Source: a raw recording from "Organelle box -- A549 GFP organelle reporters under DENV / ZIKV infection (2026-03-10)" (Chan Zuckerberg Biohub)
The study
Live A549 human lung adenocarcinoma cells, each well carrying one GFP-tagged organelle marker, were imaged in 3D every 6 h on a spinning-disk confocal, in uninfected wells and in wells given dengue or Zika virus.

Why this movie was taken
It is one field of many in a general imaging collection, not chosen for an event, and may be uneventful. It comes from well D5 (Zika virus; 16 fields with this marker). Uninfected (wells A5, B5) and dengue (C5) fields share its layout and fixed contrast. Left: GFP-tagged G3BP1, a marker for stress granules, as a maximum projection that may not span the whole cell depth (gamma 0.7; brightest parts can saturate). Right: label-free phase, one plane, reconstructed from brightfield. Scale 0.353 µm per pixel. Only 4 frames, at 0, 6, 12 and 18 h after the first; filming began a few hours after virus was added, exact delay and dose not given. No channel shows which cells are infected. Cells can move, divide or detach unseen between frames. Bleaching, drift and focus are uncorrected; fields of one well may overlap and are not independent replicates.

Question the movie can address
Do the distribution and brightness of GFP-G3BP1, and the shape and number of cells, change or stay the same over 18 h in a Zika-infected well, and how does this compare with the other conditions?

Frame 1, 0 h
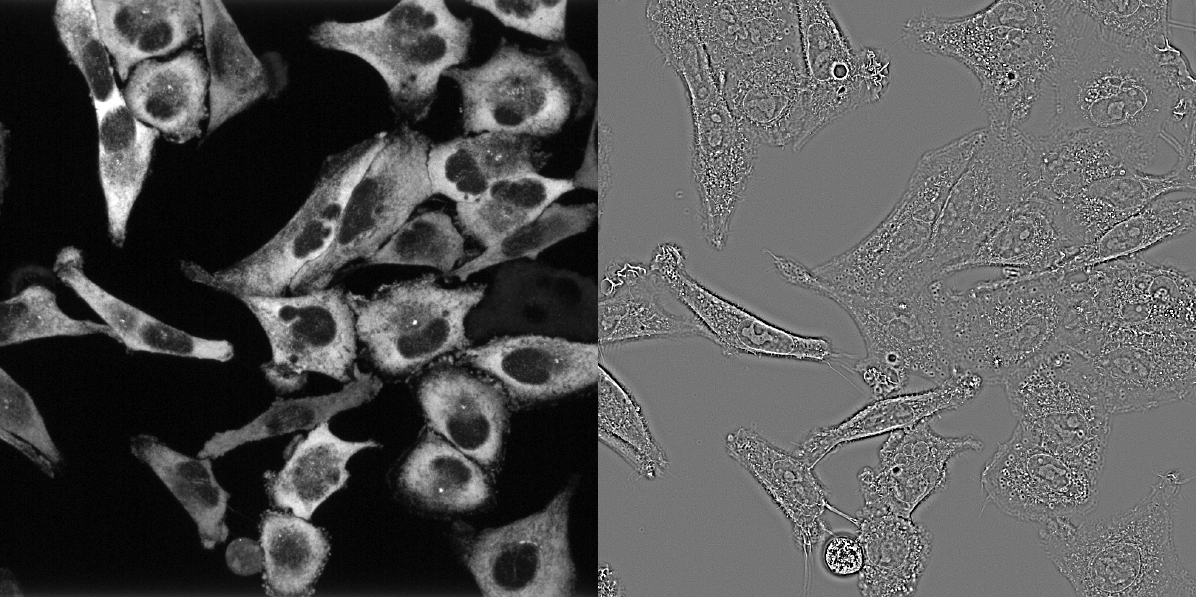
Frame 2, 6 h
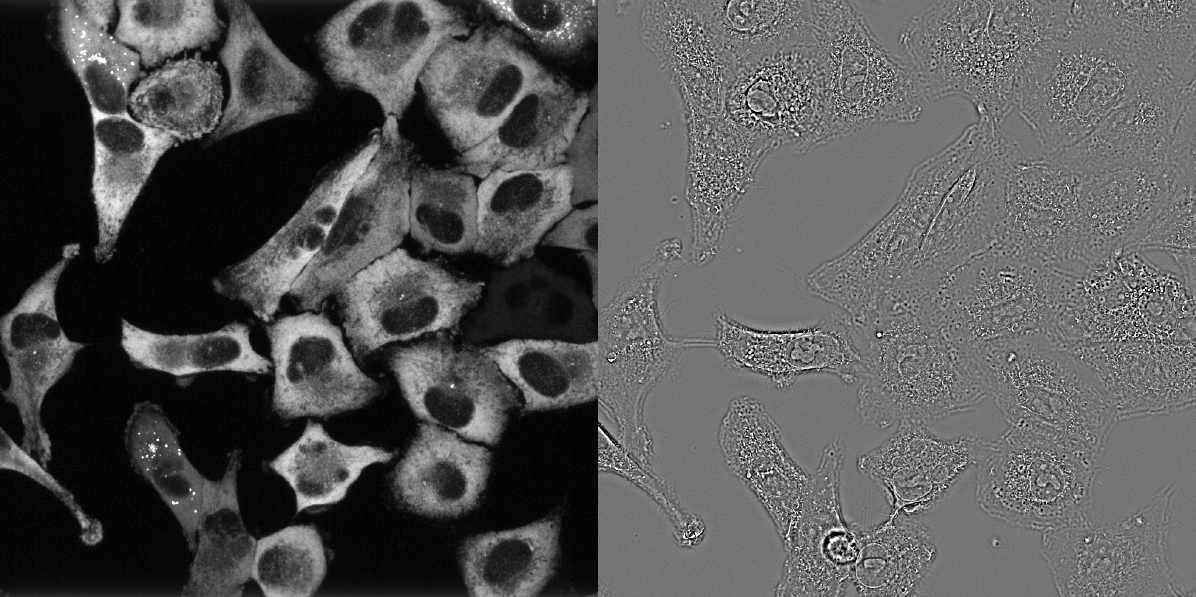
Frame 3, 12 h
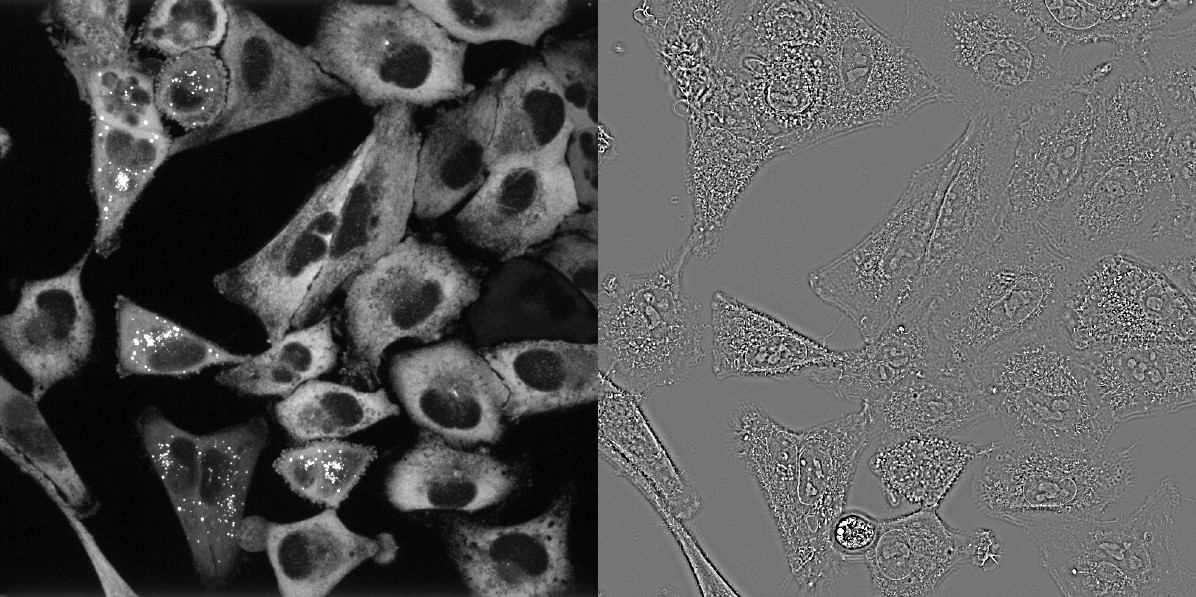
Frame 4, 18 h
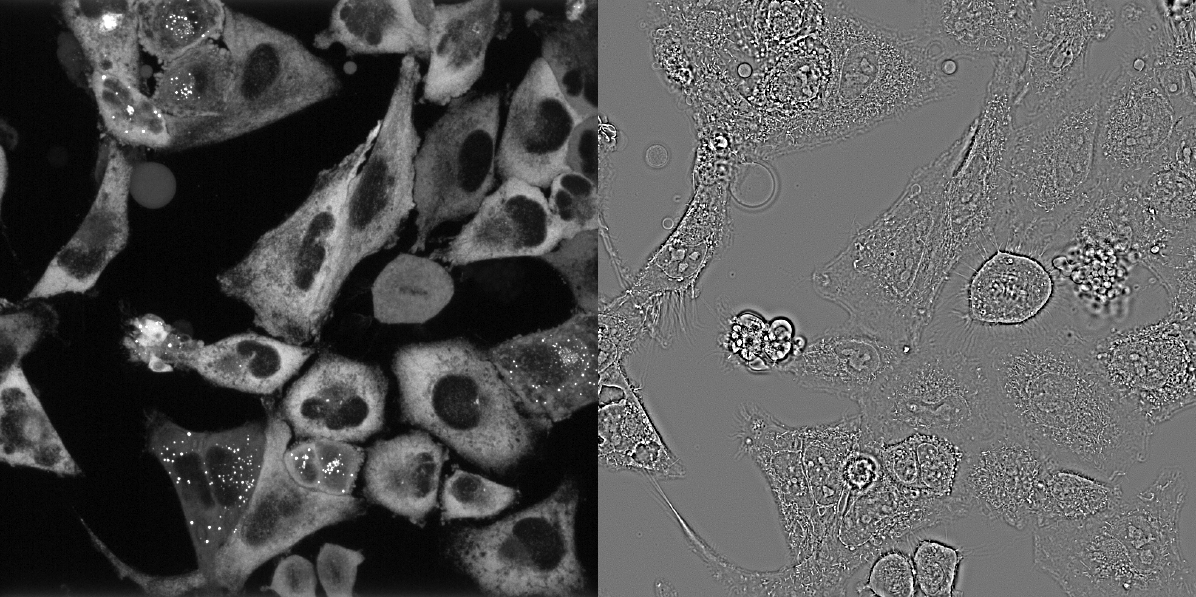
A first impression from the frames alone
Granular cells show different granule patterns, suggesting more than one kind of G3BP1 assembly. Seen: the star-shaped cell carries large, bright foci packed into clusters, while the weakly expressing pair carries many smaller, separate foci spread widely through the cytoplasm. The right-edge cell at 18 h has sparse small puncta. The patterns persist from 12 to 18 h in the star-shaped cell and the pair. Known: A549 cells can form PKR-dependent stress granules or smaller RNase L-dependent G3BP1 bodies. Inference: neighbouring cells may have taken different antiviral branches, or the same granules may differ in age, reporter level or cell shrinkage. Saturation inflates the apparent size of bright foci.

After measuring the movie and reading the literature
Clustered versus scattered G3BP1 spots: kind left unresolved
In one Zika-well field, G3BP1 spots are packed together in one compact cell (probably a cell pair) and spread out in a large flat pair; spots that can be measured singly show no size difference, but the packed clusters, which could not be resolved, are more massive than simple crowding predicts, so the movie cannot say whether there is more than one kind of granule.

The tests that would settle this, granule composition and unsaturated 3D size, cannot be done on these movies. A crowding simulation also came out against my simplest explanation. The verdict is therefore 'cannot tell'.

What is seen: by 12 h the star-shaped cell holds foci packed into clusters, while the dim pair holds foci spread widely. The star lacks such foci at 6 h and from 12 h is two compartments, probably two cells, in about 570 then 425 µm² against 1,530 then 1,150 for the pair. The right-edge cell is not sparse (41 foci).

Single, separable foci do not differ in width between star and pair: median 0.53 v 0.54 µm, 18 v 49 foci, p=0.14. The right-edge cell's are slightly narrower under looser isolation only. The widths are at the sampling limit and many peaks are saturated, so modest differences could be missed. A large one would not: the same fit gives 0.77 µm for one ZIKV_5 cell with visibly large assemblies (p=3e-6). Two ZIKV_5 cells drive a two-group preference among 43 cell measurements; without them one group is preferred.

The isolated test omits the clusters. Pair foci placed at the star's detected positions give a merged share of 0.28 where 0.73 is seen at 12 h, and 0.21 where 0.67 is seen at 18 h; area and saturation also exceed the simulated range. Either the clusters hold more foci than the detector separates, or some foci there are bigger or fused. Maximum projection, gamma and clipping inflate merging and hide this distinction. I favour one kind of small focus at higher density (about 0.6), with different assemblies in these cells at about 0.12.

Granules accompany infection in the wells filmed: at 18 h 75-133 bright maxima per 10^4 µm² in four Zika fields, 35 in one dengue field and 2-11 in three uninfected fields. Each virus is one well, and this field was already above controls at 0 h.

No paper accompanies the record. The nearest work reports that stress granules and RNase L bodies are generally mutually exclusive in A549, with stress granules in 10% of Zika-infected cells at 24 h; reviews describe the large irregular and small spherical forms. RLB-like granules can form without RNase L, so shape cannot assign the pathway. The one clear large-granule cell in ZIKV_5 is the better lead for mixed assemblies, but it is one cell, unstained, of a known kind.

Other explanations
1. Star and pair hold different assemblies (e.g. stress granules v RNase L bodies): about 0.12. For: clustered masses exceed crowding. Against: isolated foci do not differ; in linear display the clusters look partly made of round spots; a 6 h pair cell also has a tight cluster.
2. Same kind, but foci in the star's clusters have grown or fused: about 0.2. For: excess area and saturation. Against: isolated foci not larger. Not resolvable here.
3. Different stage: contributory, not exclusive, about 0.5. For: pair granular by 6 h, star by 12 h; spacing loosens. Against: one pair and one star, 4 frames.
4. Reporter level: contributory. rho 0.41-0.43 with merging but 0.20 (p=0.20) with isolated width.
5. Saturation, gamma and maximum projection create the whole contrast: about 0.05; they surely inflate it, but the spatial spread also differs.
6. Foci are noise or focus artefacts: <0.03, given few in uninfected fields at 18 h.

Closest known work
Nearest: PMC10830107 (opened, passages). Stress granules and RLBs are generally mutually exclusive in A549; at 24 h 10% of ZIKV-infected cells had stress granules. Same: virus, cell line, G3BP1, cell-to-cell variation. Differs: fixed cells with pathway markers; I did not establish the genotype for that panel.
PMC7008361 (opened, passages): poly(I:C) gives small spherical RLBs in wild-type A549 and stress granules in RNase L knockouts; composition measured.
PMC11234502 (opened): review; stress granules large and irregular, RLBs small and spherical; RLBs in flavivirus infection.
PMC13426940 (opened, passages): adenovirus mutants give either type; RLB-like granules can form without RNase L, so shape is not proof.
PMC13336449 (opened, passages): flavivirus sfRNA in PABPC1-positive RLBs.
PMC8177694 (opened, passages): variable RNase L effects between cells.
PMC6613768 (opened, passages): Zika disrupts arsenite stress granules.
Left as new: at most live, same-field variation over 18 h; no new kind of assembly.

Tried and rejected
My first draft said crowding explains the star; the simulation did not support this and the claim was withdrawn. An unisolated spot fit hit its bounds from cytoplasmic texture. Object area is not used as granule size because clusters merge. GFP totals are clipped and not interpreted. A check returned no output and was rerun as; a check failed to show an uninfected field. The density measure also counts ordinary texture: this field was already 44 per 10^4 µm² at 0 h, above uninfected fields at 0 h (11-27), so it is only a coarse comparison.

